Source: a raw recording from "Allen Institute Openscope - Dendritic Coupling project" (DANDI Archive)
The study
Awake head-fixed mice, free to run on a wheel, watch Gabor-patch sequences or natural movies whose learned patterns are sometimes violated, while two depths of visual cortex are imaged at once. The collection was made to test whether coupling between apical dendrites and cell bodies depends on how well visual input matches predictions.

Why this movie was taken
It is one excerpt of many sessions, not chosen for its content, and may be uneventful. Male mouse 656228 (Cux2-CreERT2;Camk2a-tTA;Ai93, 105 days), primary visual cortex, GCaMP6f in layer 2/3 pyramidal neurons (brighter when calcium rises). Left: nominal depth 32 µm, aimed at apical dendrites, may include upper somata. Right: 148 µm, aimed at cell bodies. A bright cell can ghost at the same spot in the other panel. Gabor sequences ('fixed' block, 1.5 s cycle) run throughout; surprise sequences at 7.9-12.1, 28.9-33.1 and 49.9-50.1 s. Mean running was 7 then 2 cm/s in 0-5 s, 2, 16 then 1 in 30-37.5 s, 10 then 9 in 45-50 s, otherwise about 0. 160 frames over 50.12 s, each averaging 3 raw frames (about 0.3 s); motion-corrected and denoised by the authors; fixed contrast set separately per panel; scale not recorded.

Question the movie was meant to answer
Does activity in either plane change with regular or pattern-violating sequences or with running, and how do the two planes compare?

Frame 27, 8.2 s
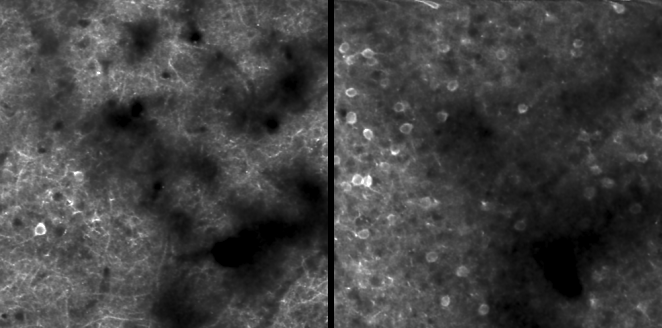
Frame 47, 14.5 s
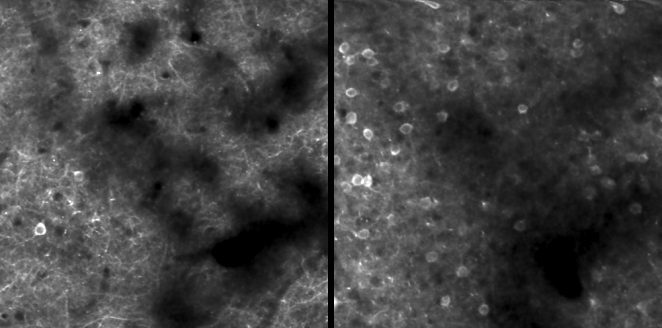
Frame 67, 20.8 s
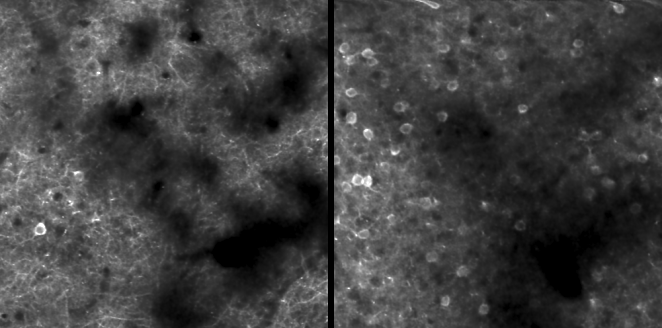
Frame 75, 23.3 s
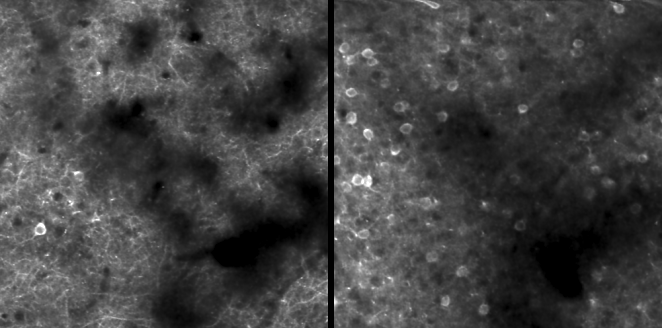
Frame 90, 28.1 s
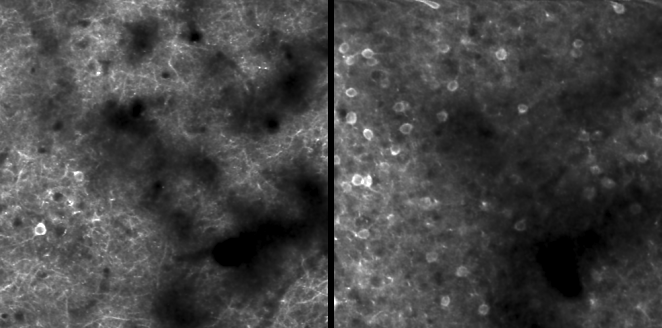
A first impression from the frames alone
A process group spanning both planes lights together, with shallow leading and a shared cycle phase. Seen: the deep patch and its two offset shallow partners brighten together at 4.1 and 5.4 s, weakly at 17.7 s, and at 30.9 s. In the first episodes the shallow parts reach most of their peak about a frame earlier. The offset argues against a ghost. New calculation: these onsets fall at about 0.9 to 1.2 s modulo 1.5 s, so they also occupy one narrow part of the cycle. Inference: one neuron's dendrites may cross both planes, with calcium entering thin distal branches first or simply filling them faster. The crescent soma itself shows no matching flare, so the parent cell is unknown.

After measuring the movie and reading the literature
Deep patch and shallow branches flash together
In one mouse, a blurred cell-body-like patch and thin branches in a plane about 116 µm above it brightened together in all four large events, probably as parts of one neuron; the branches rose slightly earlier, but so did a thin process at the deep level in three of four events, so there is no good evidence that activity began at the surface.

First, what is missing: no depth stack shows that these pieces are one cell, no full-rate data settle the lags, and the one repeat of the field was silent. All claims concern one group in one mouse.

Seen: a deep patch, thin processes in the same plane and five shallow pieces brighten together in 4 of 4 large events, with correlations of 0.80-0.86 for the shallow parts against a shifted maximum of 0.48. Correlation maps show a branching layout, with a shallow arc bending over the patch. No copy sits at matching coordinates, so crosstalk is excluded; motion is at most 0.1 px. I infer an out-of-focus layer 2/3 soma with its own dendrites. The crescent cell flares separately.

Shallow pieces rose before the patch in 19 of 20 comparisons. That is real but not specific to depth: a thin deep process also led in 3 of 4 events, and against it shallow pieces were earlier 8 times, tied 4 and later 8. Thin versus thick, or sharp versus blurred, is the simpler reading. The exception is 17.7 s, where three shallow pieces led the deep process by 0.15-0.23 s. With 0.3 s frames and temporally denoised data, one such event cannot support distal initiation. In the five other movies shallow lag was near zero in four, and in the fifth deep partners led as much.

The six main patch events fall at 0.85-1.05 s of the 1.5 s cycle (p=0.0001). Other cells prefer other phases, and 289 pooled events show none (R=0.03). This fits ordinary driving by one stage of the sequence.

Beyond the first reading, the branches share events unequally. Summed over four frames, S1/S2 is 2.5, 0.39, 2.1 and 0.77 while the patch varies much less (54, 56, 51, 68). At 19.2 s the patch rose with almost nothing shallow. Measurements against a single-neuron reading: the two patch halves and the two S2 halves also change ratio, a second component splits the group, and at 46.3 s the deep thin process rose more than the patch. Two similarly tuned neurons therefore remain a serious rival (28%).

The nearest work, layer 5 tuft imaging in V1, found shared events, loss of somatic events towards the tuft, and only rare, small branch-specific events (PMC6974354). In L2/3, sister branches can differ strongly in back-propagated calcium (PMC8979587). What would be new is only an awake L2/3 example during Gabor sequences, from four events. The record gives the coupling question without a result, and I found no paper from this dataset. Observation confirmed; single neuron likely; distal-first entry not supported.

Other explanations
1. Two similarly tuned neurons interleaved. For: S1 and S2 rank oppositely across events; a second component (10% of variance) splits deep thin, S1, (67,111) from patch, S2, link; the two halves of the patch also change ratio, 1.35 to 0.65-0.93; patch is oversized; at 46.3 s deep thin rises more than the patch. Against: first component 71%; S1 correlates 0.74-0.78 with S2 and spot in frame differences; lag grouping does not match the split. About 28%.
2. Distal-first calcium entry. For: shallow precedes patch in 19 of 20 comparisons; at 17.7 s S1, spot and (67,111) precede the deep thin process by 0.15-0.23 s. Against: in the other 3 events shallow and deep thin tie (means 0.00, +0.04, -0.02 s), and S2 never leads deep thin. About 5%.
3. Crosstalk or motion: excluded for the large events.
4. Crescent soma as parent: not supported, its flare is separate.
5. Neuropil or network synchrony alone: unlikely (sharp thin structures, annulus subtraction). About 2%.

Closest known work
Nearest: PMC6974354 (opened by passages): layer 5 V1, semi-simultaneous soma, trunk and tuft GCaMP6. Same: shared soma-tuft events, somatic events lost towards the tuft. Differs: layer 5; about 3% branch-specific events, limited to the smallest amplitudes. Left as new: only a layer 2/3 example, in Gabor sequences, with unequal branch amplitudes in four events.
PMC8979587 (opened by passages): mouse L2/3 sister branches differ in back-propagation calcium, some need added synaptic input; single identified cells under controlled stimulation, not two-plane imaging in awake mice.
PMC10860604 (opened by passages): L2/3 and L5 dendrites or somata with Gabor sequences, not the same neurons; cites Kerlin 2019, Smith 2013, Larkum 2007 for imperfect coupling (those were not opened).
PMC13050696 (opened by passages): review of variable back-propagation, mainly L5 and CA1.
PMC2034355 (opened by passages): smaller compartments have faster calcium rise and decay; spine versus dendrite, synthetic dye, milliseconds, so only an analogy. It also says geometry alone did not suffice without lower buffering.
PMC10192216: abstract only.

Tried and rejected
Ghosting. Motion, repeated frames, saturation, local focus gain. Crescent as parent. Phase locking as a sampling artefact: pooled R=0.03; for the patch 1.5 s is the strongest period (0.60) but 1.7 s reaches 0.50, so the periodogram alone is weak. Shallow lead as a general property: near zero in 4 of 5 other movies. Same group ten days earlier: silent. Branch ratio against running or surprise: not testable with four events. Earlier statement that thin and shallow lead equally throughout: narrowed to 3 of 4 events after a check. Earlier statement that the patch is nearly constant: by area with an early baseline 54, 77, 51, 68, so a 1.5-fold range. Averaging and denoising: each frame averages 3 raw frames (0.3 s), so lags of 0.1-0.2 s are interpolations; the authors' temporal denoising could blur weak or thick structures differently and could contribute to the lead. The excerpt is 50 s of a longer session. Neither projection nor averaging creates offset structures in two separately recorded panels.

